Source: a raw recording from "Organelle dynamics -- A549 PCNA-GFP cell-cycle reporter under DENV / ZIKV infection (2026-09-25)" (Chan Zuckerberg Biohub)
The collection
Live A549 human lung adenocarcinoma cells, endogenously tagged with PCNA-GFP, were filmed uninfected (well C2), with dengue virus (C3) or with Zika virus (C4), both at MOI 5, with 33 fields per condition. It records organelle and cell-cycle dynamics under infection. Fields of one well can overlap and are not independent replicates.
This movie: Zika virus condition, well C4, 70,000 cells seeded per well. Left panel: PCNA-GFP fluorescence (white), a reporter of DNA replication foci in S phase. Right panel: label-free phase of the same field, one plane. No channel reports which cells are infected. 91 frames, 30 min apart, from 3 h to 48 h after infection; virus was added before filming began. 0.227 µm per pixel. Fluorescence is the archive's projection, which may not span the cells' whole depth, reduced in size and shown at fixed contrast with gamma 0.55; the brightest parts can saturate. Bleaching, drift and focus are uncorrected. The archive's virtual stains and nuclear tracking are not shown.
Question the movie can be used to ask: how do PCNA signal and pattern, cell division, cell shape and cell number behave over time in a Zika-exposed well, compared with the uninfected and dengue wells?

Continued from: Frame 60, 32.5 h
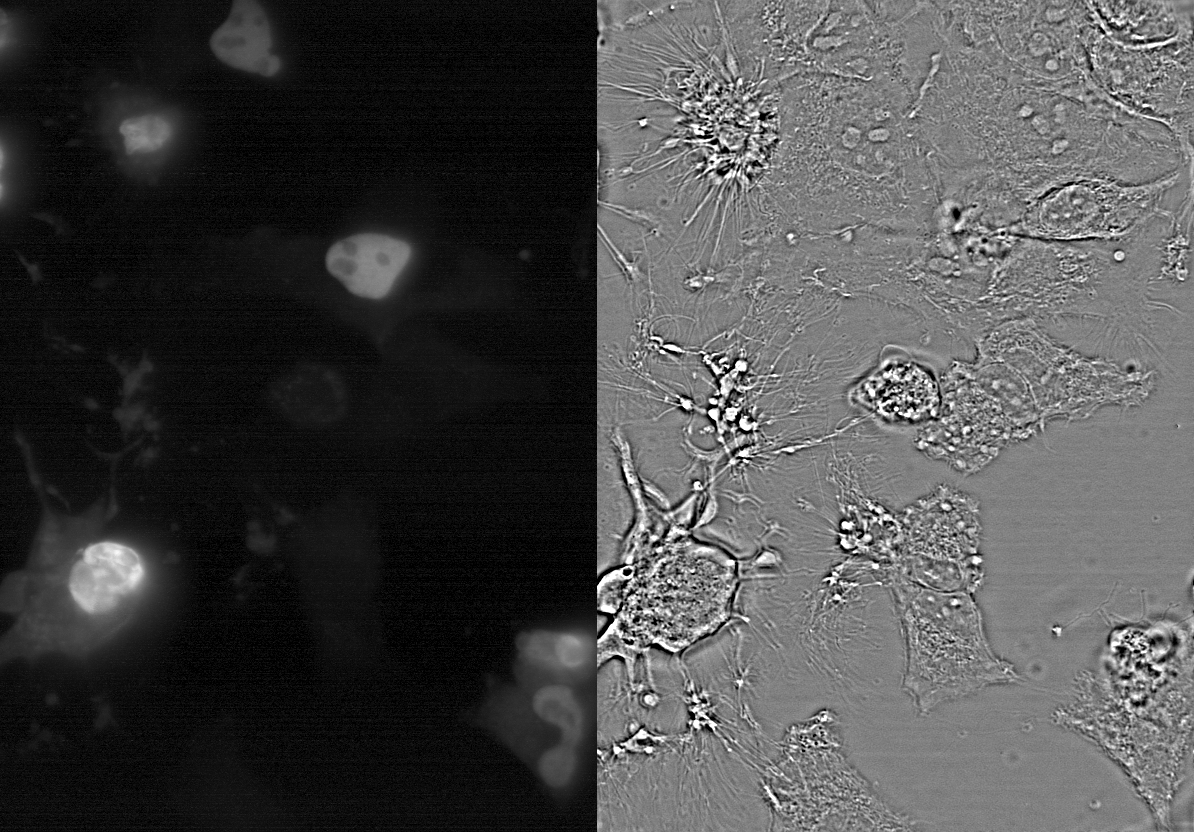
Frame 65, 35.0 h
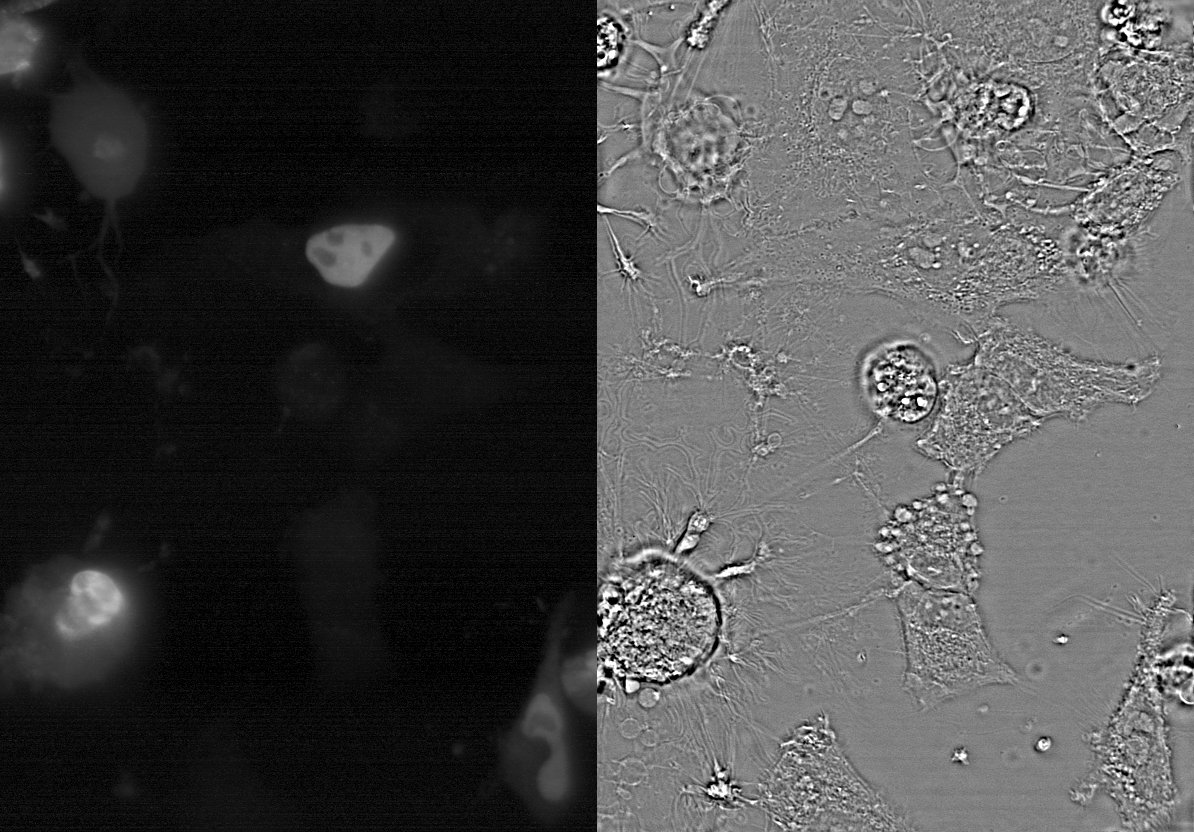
The upper-left collapsed cell loses its nuclear compartment, a late step that makes death the strongest reading. Its shrunken nucleus holds PCNA until 34 h, but by 34.5 h PCNA fills the rounded body and its tethers, leaving a small brighter remnant. In apoptosis elsewhere, caspases dismantle nuclear pores and lamina; that probably happens here, though mitotic-like envelope breakdown is not formally excluded. Retained PCNA suggests the plasma membrane is still holding.

The giant cell rounds up by 33.5 h and keeps PCNA in a folded, shrinking nucleus, so it lags behind; its shed fragments fade.

Collapse reaches the epithelial-like patch: a cell with little visible PCNA contracts by 34 h, leaving retraction fibres, and remains compact at 35 h without clear daughters. In the pair below the teardrop, the upper cell gains rounded peripheral vesicles or blebs, possibly early stress.

The budded upper daughter stretches into a spindle and leaves the field by 35 h. Its sister still lacks foci 27 h after division.

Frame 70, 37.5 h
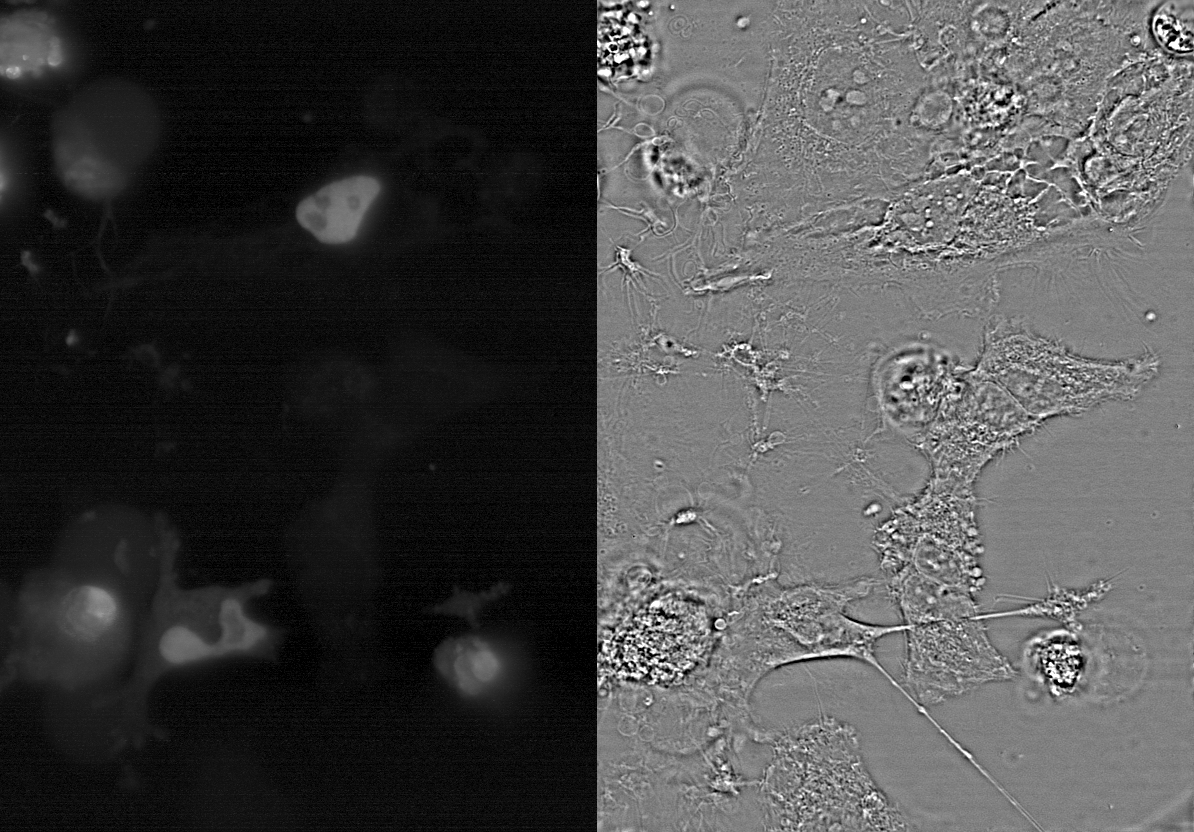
The dying cells enter a swelling phase. The upper-left cell inflates a large, clear balloon by 35.5 h, leaving its dense contents to one side. PCNA fills the balloon, so its membrane probably still holds. The giant cell stays compact until 37 h, then by 37.5 h has lost its smooth boundary, with a dimmer nuclear PCNA signal and PCNA haze in broad pale blebs around it. Water entry after failing ion control, as in secondary necrosis elsewhere, would explain this, and PCNA may be starting to leak.

The PCNA-bright crescent-nucleus cell instead migrates rapidly across the open ground to the giant cell. It leads with a ruffling lamella, its nucleus keeps bending, and by 37 h its tail has stretched into a thread ending in a PCNA-filled remnant, as front protrusion outpaces rear release. Cytoplasmic PCNA is therefore compatible with vigorous motility.

In the pair below the teardrop, the upper cell loses many peripheral vesicles, so that change was partly reversible. The remaining daughter has no foci 29.5 h after division.

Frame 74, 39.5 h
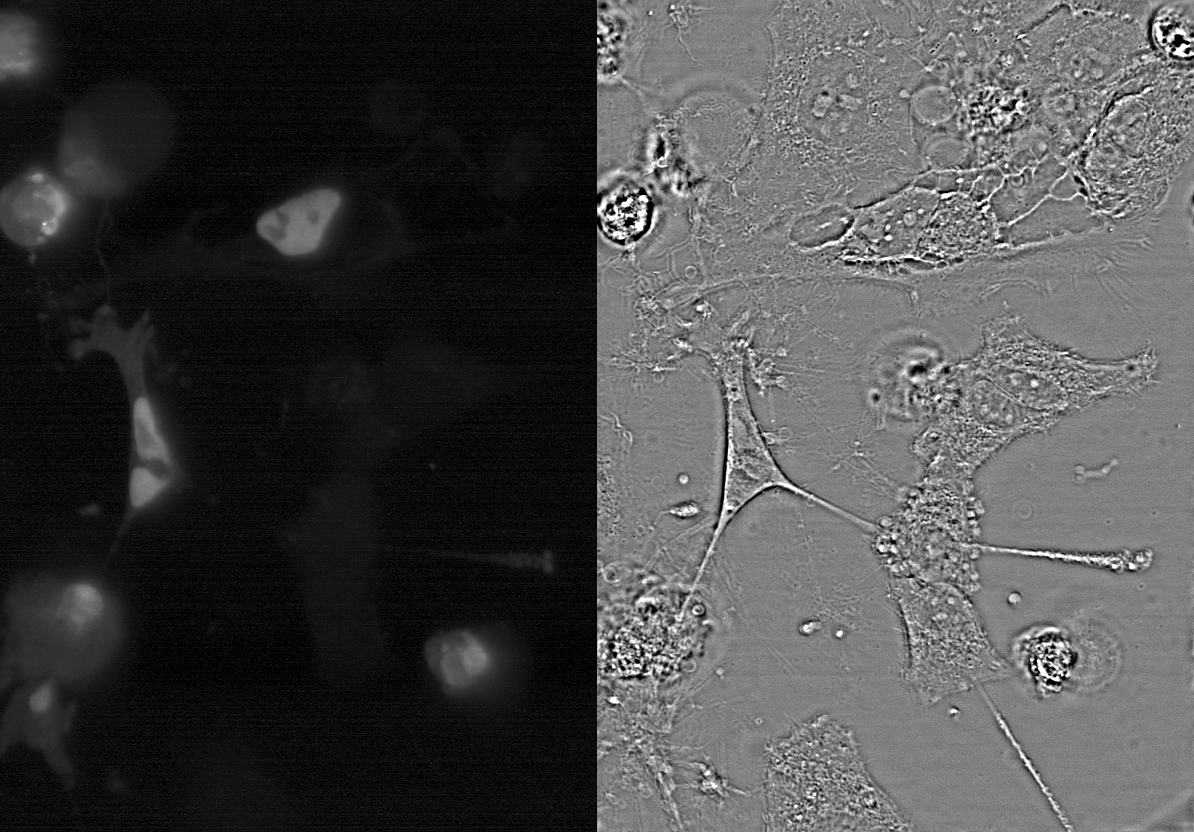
The PCNA-bright motile cell is pulled in opposite directions and probably loses a piece of its nucleus. It turns away from the collapsed giant cell and sends a forked lamella across open ground toward the dying upper-left group by 38–38.5 h, while a second lamella spreads in the opposite direction below the giant cell. By 39 h its rear nuclear lobe is drawn into a long spike whose tip reaches that lower lamella. At 39.5 h the body has moved up and the spike has recoiled, but a small, compact PCNA-bright piece now sits in the lower lamella, cut off from the main nucleus. Traction on a stretched nucleus is the likeliest cause; there is no rounding or PCNA dispersal, so this is not mitosis. The two remaining lobes still surround a PCNA-poor zone. The tail thread runs to the flat pair and re-emerges beyond it, so it is probably intact.

The remaining daughter retracts into a smaller outline bordered by clear compartments and strands. The upper-left cell showed similar edges before collapse, so this may be early damage, yet its nucleus stays smooth and free of foci 31.5 h after division.

Around the giant cell, the PCNA haze dims and shrinks, suggesting leakage or bleb loss, while a nuclear remnant persists. A rounded body with clumped PCNA drifts in at the left margin, probably another dying cell.

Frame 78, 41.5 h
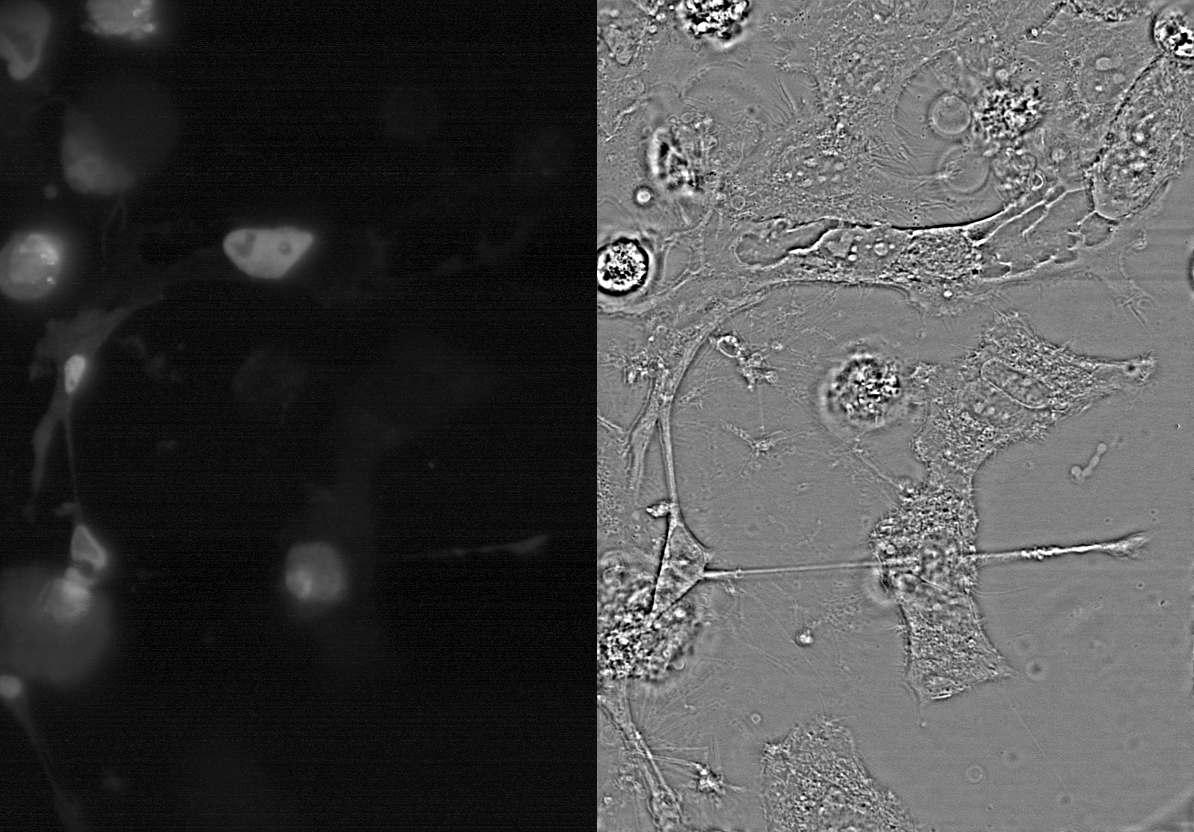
The PCNA-bright motile cell pulls a second piece off its nucleus without visible mitosis. The nucleus stretches into a dumbbell by 40 h. By 40.5 h a compact piece sits in the forward lamella while the larger part stays at the rear, and a thin strand joins them as they move apart; the small piece below the giant cell moves on with its own lamella and tail. PCNA remains nuclear in each piece, so any envelope rupture must have been small or quickly resealed. Branching protrusions probably pull against a strongly anchored rear, which slides back toward the giant cell. I cannot tell whether the strand contains chromatin.

An upper flat cell with little visible PCNA divides, the first clear division since 20 h. It has one large nucleus at 40 h, contracts onto retraction fibres at 40.5 h with its nuclear outline gone, is two separating bodies at 41 h, and by 41.5 h is two flat cells, each with its own nucleolus-bearing nucleus. Mitosis is therefore still possible among collapsing neighbours.

A spread cell with a large, dimmer PCNA-positive nucleus enters at the upper left by 41 h. The collapsed PCNA-bright body drifts onto the flat pair, confirming weak attachment. The remaining daughter elongates, without foci 33.5 h after division.

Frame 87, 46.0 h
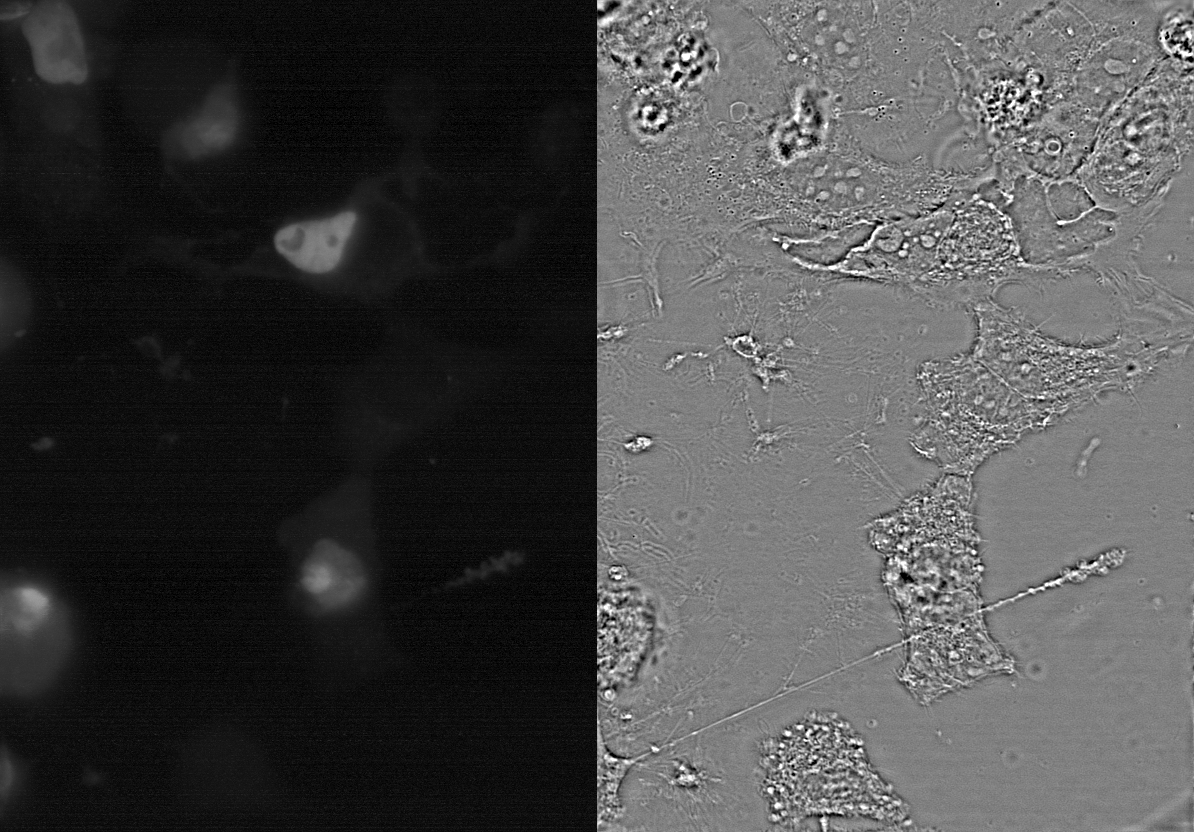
The PCNA-bright motile cell tears itself into two nucleated bodies without visible mitosis. Its forward and rear nuclear pieces draw together at 42.5 h and look linked at 43 h, then stretch apart on a thin strand at 43.5 h. By 44 h one body crawls toward the left margin on a fine tether while the other slides below the giant cell, dragging the long tail thread with it; the small piece shed earlier comes to lie there, against the lower body. The tether beads by 45 h and is gone by 46 h. Opposing traction probably split one cell (cytofission), though two entangled cells, or a binucleate one, remain possible.

The lower-margin flat cell divides. It rounds into a sphere at 44 h, narrows at 44.5 h, and by 45 h is flat and blebby again, with a straight new cleft crossed by a bright bridge separating it from a cell just beyond the margin. With the division in the upper patch four hours earlier, proliferation clearly continues late in this field, at least among cells with little visible PCNA.

The upper-left dying cell's balloon is nearly empty of PCNA by 46 h, after fading gradually, while its dense remnant slides aside; slow leakage through a failing membrane is likely. The PCNA-bright corpse stays on the flat pair, perhaps bound or engulfed. The remaining daughter retracts further but keeps a smooth nucleus, without foci 38 h after division.

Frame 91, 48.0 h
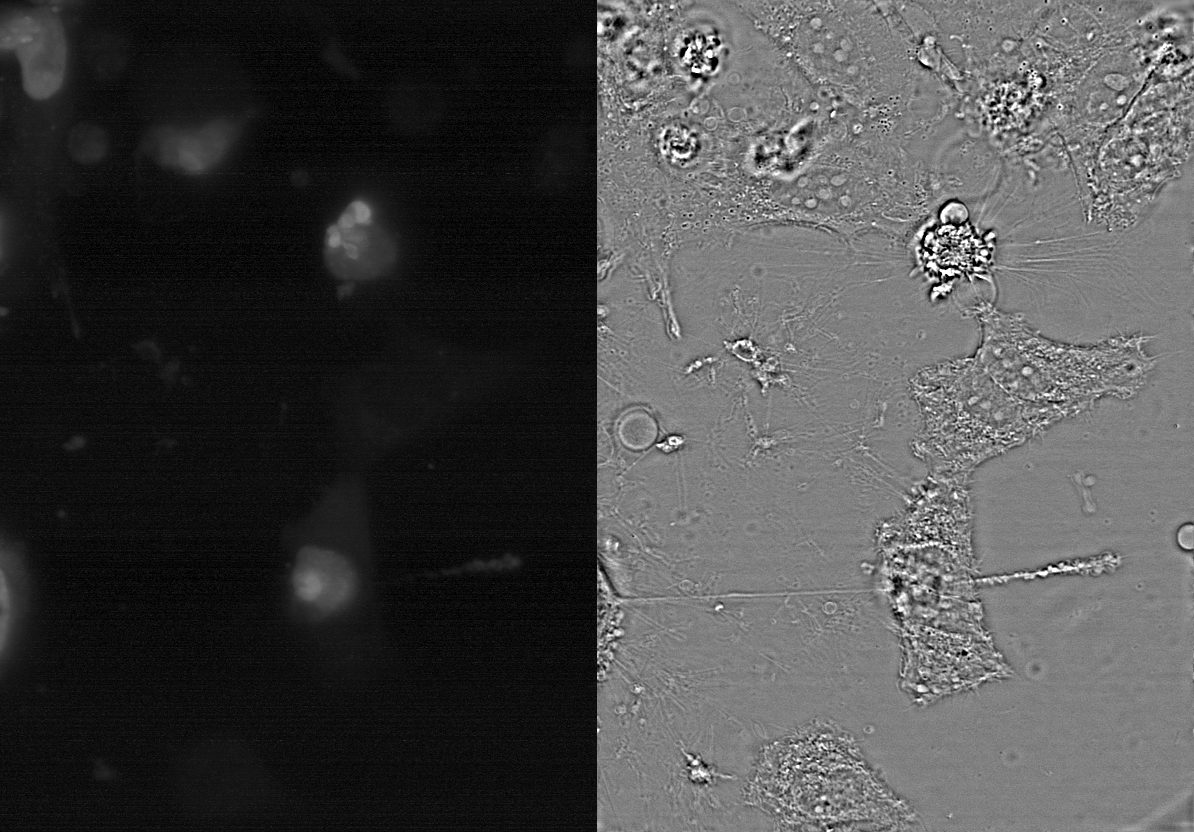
The remaining PCNA-bright daughter collapses, ending about 40 h of follow-up after its division without visible replication foci. It stays spread with a smooth, nucleolus-excluding nucleus until 47 h. By 47.5 h it contracts onto retraction fibres, blebs, and its nucleus crumples. By 48 h it is a compact ball with PCNA in several bright clumps plus a weaker cytoplasmic pool. This looks like nuclear fragmentation, so apoptosis is the strongest reading; mitosis would disperse PCNA. Its earlier retraction and edge compartments probably preceded death, as in the upper-left cell, though infection is unmarked.

The rounded body with clumped PCNA at the left margin, mostly out of view at 46 h, shows again at 46.5 h with bright rings and clumps inside a much wider, faint PCNA halo. It is probably the same dying cell, now swelling as others did after collapse.

The tail thread stays taut while its left end swings toward the giant cell, so the cell holding it is probably still moving. The PCNA-bright corpse remains on the flat pair. The lower-margin cell still meets its new neighbour along a cleft at 46.5 h, then loses its blebs and flattens by 48 h, the normal respreading of a daughter entering interphase.

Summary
PCNA clamps polymerases to replicating DNA, so its foci mark S phase, and its spread through the cell marks nuclear envelope breakdown at mitosis. One cell finishes S phase between 3 and about 6 h, its fine foci giving way to large late clusters. It enters mitosis by 7.5 h and has two daughters by 8 h. Several PCNA-dim neighbours divide between about 8.5 and 20 h, and two more at 41 and 45 h, so exposure does not stop proliferation here. Neither bright daughter shows replication foci: one leaves view by 35 h, and the other collapses at 47.5 h with clumped PCNA.

From 23 h, cells contract, bleb and fail to respread, beginning with a vacuolated PCNA-bright cell and two granule-rich sisters. The giant, probably polyploid cell collapses at 31 h and its neighbours by 31.5–32 h. Dying cells retain PCNA for hours, then some swell and slowly lose it, consistent with late membrane failure. Apoptosis followed by secondary necrosis is plausible. Other cells stay spread, and one migrates vigorously. Zika cytopathic effect fits the timing, but infection is unmarked.

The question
The movie answers partly, for this field only. PCNA shows one clear S phase and mitosis (3–8 h), then no clear foci in its daughters. Divisions cluster before 20 h; I find none from 20 to 40 h, then two. Cell shape shifts from mostly spread (14 h) to repeated rounding, blebbing and collapse (26.5, 35 and 48 h). Cell number probably rises, then attached cells are lost, but migration across the field edges prevents a reliable count. Few cells have readable PCNA. Two uninfected fields instead fill with cells, show S-phase nuclei throughout and no comparable wave of collapse. One dengue field shows collapse by 27 h, and a second Zika field between 21 and 27 h, though S-phase foci persist in that Zika field. The deaths therefore go with virus exposure in these few fields; single wells and no infection marker leave the cause open.

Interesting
1. The daughters lack foci for about 27 and 40 h after division, whereas daughters in an uninfected field formed foci after 6 to 11 h. This could mean prolonged G1, quiescence or stress arrest, perhaps infection-linked. I am fairly sure of the absence, but not of the cause. Pulse EdU, stain p21, phospho-Rb and Zika envelope protein, and compare sister pairs across wells.

2. Clear edge compartments precede collapse in the upper-left cell and, less distinctly, the remaining daughter. They could be vacuoles or gaps left by retraction. The order is visible; a causal link is uncertain. Combine membrane, ER and fluid-uptake dyes with caspase and membrane-integrity reporters, then test caspase or ROCK inhibition.

3. The PCNA-bright motile cell sheds one nuclear piece at 39.5 h, separates the rest into two, and becomes two bodies (40–46 h) without visible mitosis. Traction-driven cytofission is plausible, with moderate confidence; a binucleate cell or entangled cells remain possible. Image DNA, lamin and membrane in 3D at short intervals, with myosin inhibition. Its cytoplasmic PCNA is not distinctive, since uninfected cells show it too.

